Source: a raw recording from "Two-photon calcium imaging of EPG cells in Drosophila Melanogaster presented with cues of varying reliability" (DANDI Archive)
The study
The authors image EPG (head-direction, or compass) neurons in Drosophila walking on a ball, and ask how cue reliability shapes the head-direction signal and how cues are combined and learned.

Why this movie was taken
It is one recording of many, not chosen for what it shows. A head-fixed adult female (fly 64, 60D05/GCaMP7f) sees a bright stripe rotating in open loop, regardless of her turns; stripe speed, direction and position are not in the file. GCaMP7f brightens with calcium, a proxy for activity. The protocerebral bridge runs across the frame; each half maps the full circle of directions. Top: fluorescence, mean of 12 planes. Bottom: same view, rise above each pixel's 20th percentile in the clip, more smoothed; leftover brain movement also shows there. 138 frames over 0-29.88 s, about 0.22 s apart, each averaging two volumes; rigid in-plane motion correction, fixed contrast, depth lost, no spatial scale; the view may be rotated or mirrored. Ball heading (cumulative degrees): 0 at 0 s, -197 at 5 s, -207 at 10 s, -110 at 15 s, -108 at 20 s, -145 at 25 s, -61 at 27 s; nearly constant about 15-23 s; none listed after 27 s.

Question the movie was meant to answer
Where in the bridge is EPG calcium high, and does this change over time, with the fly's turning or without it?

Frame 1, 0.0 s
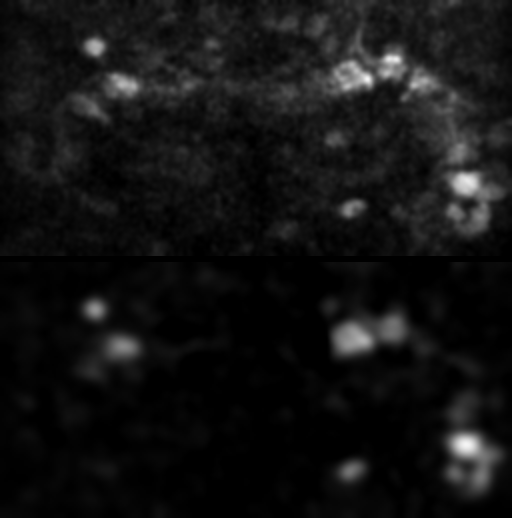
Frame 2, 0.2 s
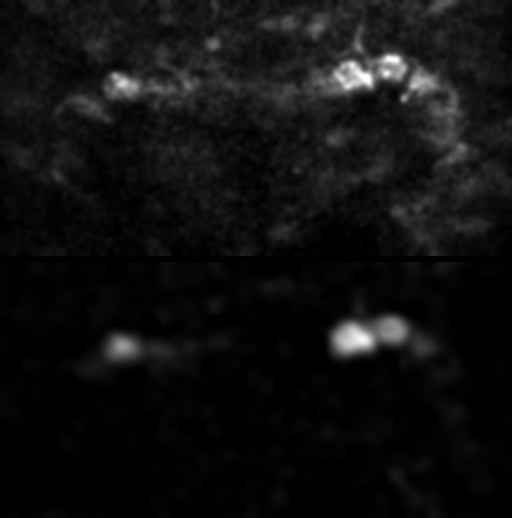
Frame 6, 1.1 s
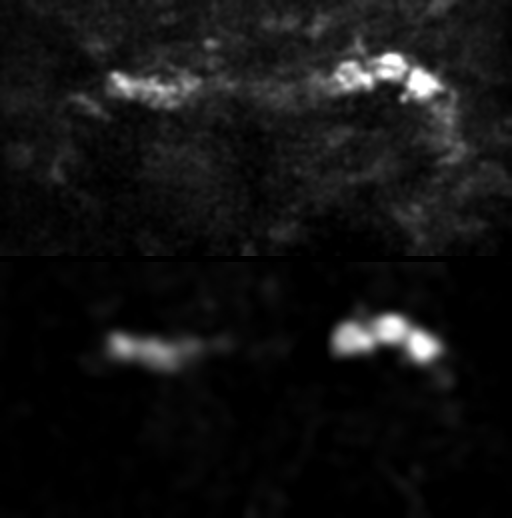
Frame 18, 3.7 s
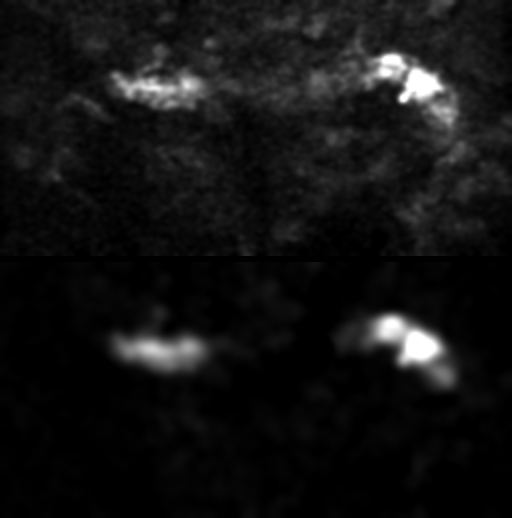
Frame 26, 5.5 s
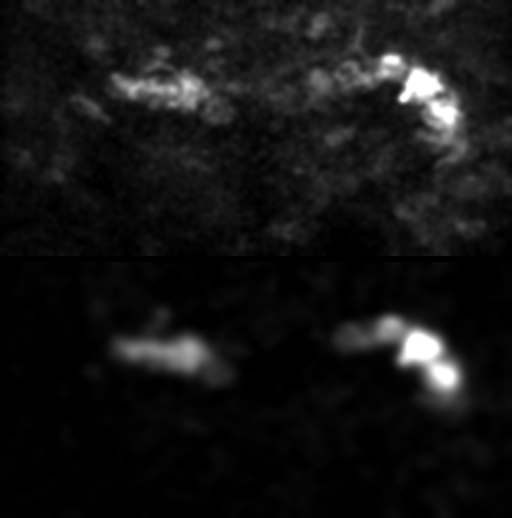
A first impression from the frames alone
Turn direction may depend on where the bump is: negative turns in one sector, positive turns in the other. The notes ask whether turning moves the bump; the reverse relation deserves a look. The two clear negative turning bouts (0-5 s, -197 deg; 23-25 s, -37 deg) both occur while the bump lies from the opening pair to the third/fourth glomerulus of the brighter half. The two clear positive bouts (11-14 s, +98 deg; 25-27 s, +84 deg) both occur while it lies across the cut or on the midline-side glomeruli. If the bump follows the stripe, its phase reports stripe position relative to the fly. Steering toward or away from the stripe would then give a turn sign set by bump phase. A pure optomotor response to one constant stripe direction should not reverse sign. With only four bouts, and little turning during the first crossing (8-11 s), chance is a real alternative.

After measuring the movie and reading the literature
Turning follows the circling stripe in two flies
In two of five flies watching a circling stripe, turning swings left and right in step with the fly's compass signal, probably a known stripe-steering reflex; in the fly that prompted the idea, four turning bouts do not establish it.

What could not be tested comes first: the stripe's position is not in these files, so no cause of turning can be proved here, and the clip that prompted the idea fails the tests that can be run.

In that clip (fly 64), the four bouts have the listed signs. The two negative ones share a compass-bump sector (183-232 and 185-228). The two positive ones do not (43-74; 296-360), and the bump crossed 312-26 once with no turning. Thirteen of 27 seconds are still. Half-split prediction gives negative R2, and autocorrelated noise matches the fit with p 0.23; shift, phase-randomised and bout-flip tests give 0.074, 0.036 and 0.19. The reader's premise is also unsafe: this bump moves 18-20 deg/s, unevenly, while Methods list stripe speeds from 30 deg/s.

Other flies do show the relation, in two of four. In fly 30 the bump circles at -184 deg/s and a phase at that speed explains 91% of turning; halves predict each other (R2 0.78 and 0.92). In fly 63 it circles at -92 deg/s and explains 58%; halves correlate (r 0.86 and 0.80) but predict amplitude poorly (R2 0.07 and 0.35). Fly 63 barely turned for its first 6-7 s while the bump changed phase, so phase is not sufficient. Fly 66 has a matching rhythm but its bump phase does not predict turning; fly 62 shows nothing. P values are uncorrected. Fly 30's 2-s cycle lies at the 1-Hz sampling limit, so its waveform is unknown.

The best reading for flies 30 and 63 is that turning depends on where the stripe is, plus a motion-driven bias. That is inferred from bump speeds close to listed stripe speeds and from repeated sign reversal. Whether the fly approaches the stripe, avoids it, or shows position-gated optomotor turning is unresolved. A compass-to-goal comparison predicts the same: bump phase adds nothing in fly 30 and slightly more in fly 63, where self-motion could explain it.

This is known behaviour. Flying flies reverse steering as a revolving bar nears the midline. Walking flies turn with gratings behind and against high-contrast gratings in front. Walking flies correct after bar jumps while the EPG phase follows the bar. The source paper's searched passages do not relate turning to stripe or bump position; its Extended Data Fig. 7 uses such rotations but was not seen. Image averaging cannot create locking to an independent ball signal, but an excerpt of about 1.5 bump cycles can easily create a false pattern in the main movie. What remains is a caution: in some open-loop trials the fly's own turning is stimulus-locked, so visual and self-motion drives on the compass are not independent.

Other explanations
1. Chance or bout structure, main movie: bout-flip p 0.19, circular shift 0.074, AR1 0.23; about 55% there. Unlikely for fly 30; possible for fly 63 at a few percent. 2. Position-gated optomotor and anti-directional turning: walking flies turn with gratings behind them and against high-contrast gratings in front. A circling bright stripe could then reverse turn sign without attraction. Not excluded; it is also a stripe-azimuth effect, about 25% as the specific mechanism. 3. Uniform optomotor response to constant motion: contradicted by sign reversal in flies 30 and 63; stripe reversal in the main movie is not excluded, about 5%. 4. Turning moves the bump: closed-loop correlation -0.86, main +0.21; main bump advances about 550 deg while heading nets -61; about 5% as the main cause. 5. Compass-versus-goal steering: same prediction as azimuth steering. Fly 30: bump phase adds nothing over linear phase (0.89 v 0.91); fly 63: slightly more (0.66 v 0.58; residual r 0.53), which self-motion acting on the bump could also give. 6. Arousal: fly 63 hardly turned for its first 6-7 s while the bump changed phase, so phase alone does not produce turning.

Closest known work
Nearest opened: PMC10115446 (passages): tethered flying flies viewing a revolving bar steer counter-directionally, then syn-directionally, with the change near the midline. Same: turn sign depends on bar position at constant direction. Differs: flight, no EPG imaging. It cites Bahl et al. 2013 for orientation to bars in tethered walking flies (not opened). PMC10522332 (passages): tethered walking flies turn syn-directionally to gratings behind and anti-directionally to high-contrast gratings in front. Same: walking on a ball, sign depends on stimulus position. Differs: gratings, not a circling stripe; no EPG imaging. PMC3922833 (passages): positional plus velocity steering to figures, in flight. PMC10881393 (passages): EPG phase follows open-loop bar jumps and walking flies then correct their heading; jumps, not rotation. PMC10881397 (passages): cue jumps and head-direction-based steering. Left as new: only the simultaneous view of turning and EPG bump during continuous rotation, in two flies.

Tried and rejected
Naive shuffle (p 0.003) rejected because turning comes in bouts. Circular shift for fly 30 (p 0.148) went against it but is uninformative for a 2-s cycle sampled at 1 Hz, since even shifts preserve it. The scan over speeds for fly 30 cannot separate 175 from its alias near 185 deg/s. Could not be run: turning against recorded stripe position; approach versus avoidance (bump offset unknown, view may be mirrored); more trials per fly. Artefacts: plane averaging, smoothing, in-plane registration and the 30-s excerpt cannot create locking between calcium images and an independently recorded ball; they can bias bump phase by some degrees (left-right SD 8.6 deg in the main movie, 13-17 in flies 30 and 63). The excerpt is the likeliest source of a false pattern in the main movie, as it holds only about 1.5 bump cycles. Possible clock offset between ball and imaging was not testable. Relevant-paper searches for walking stripe fixation and EPG open-loop tracking returned nothing useful; quota then ended.

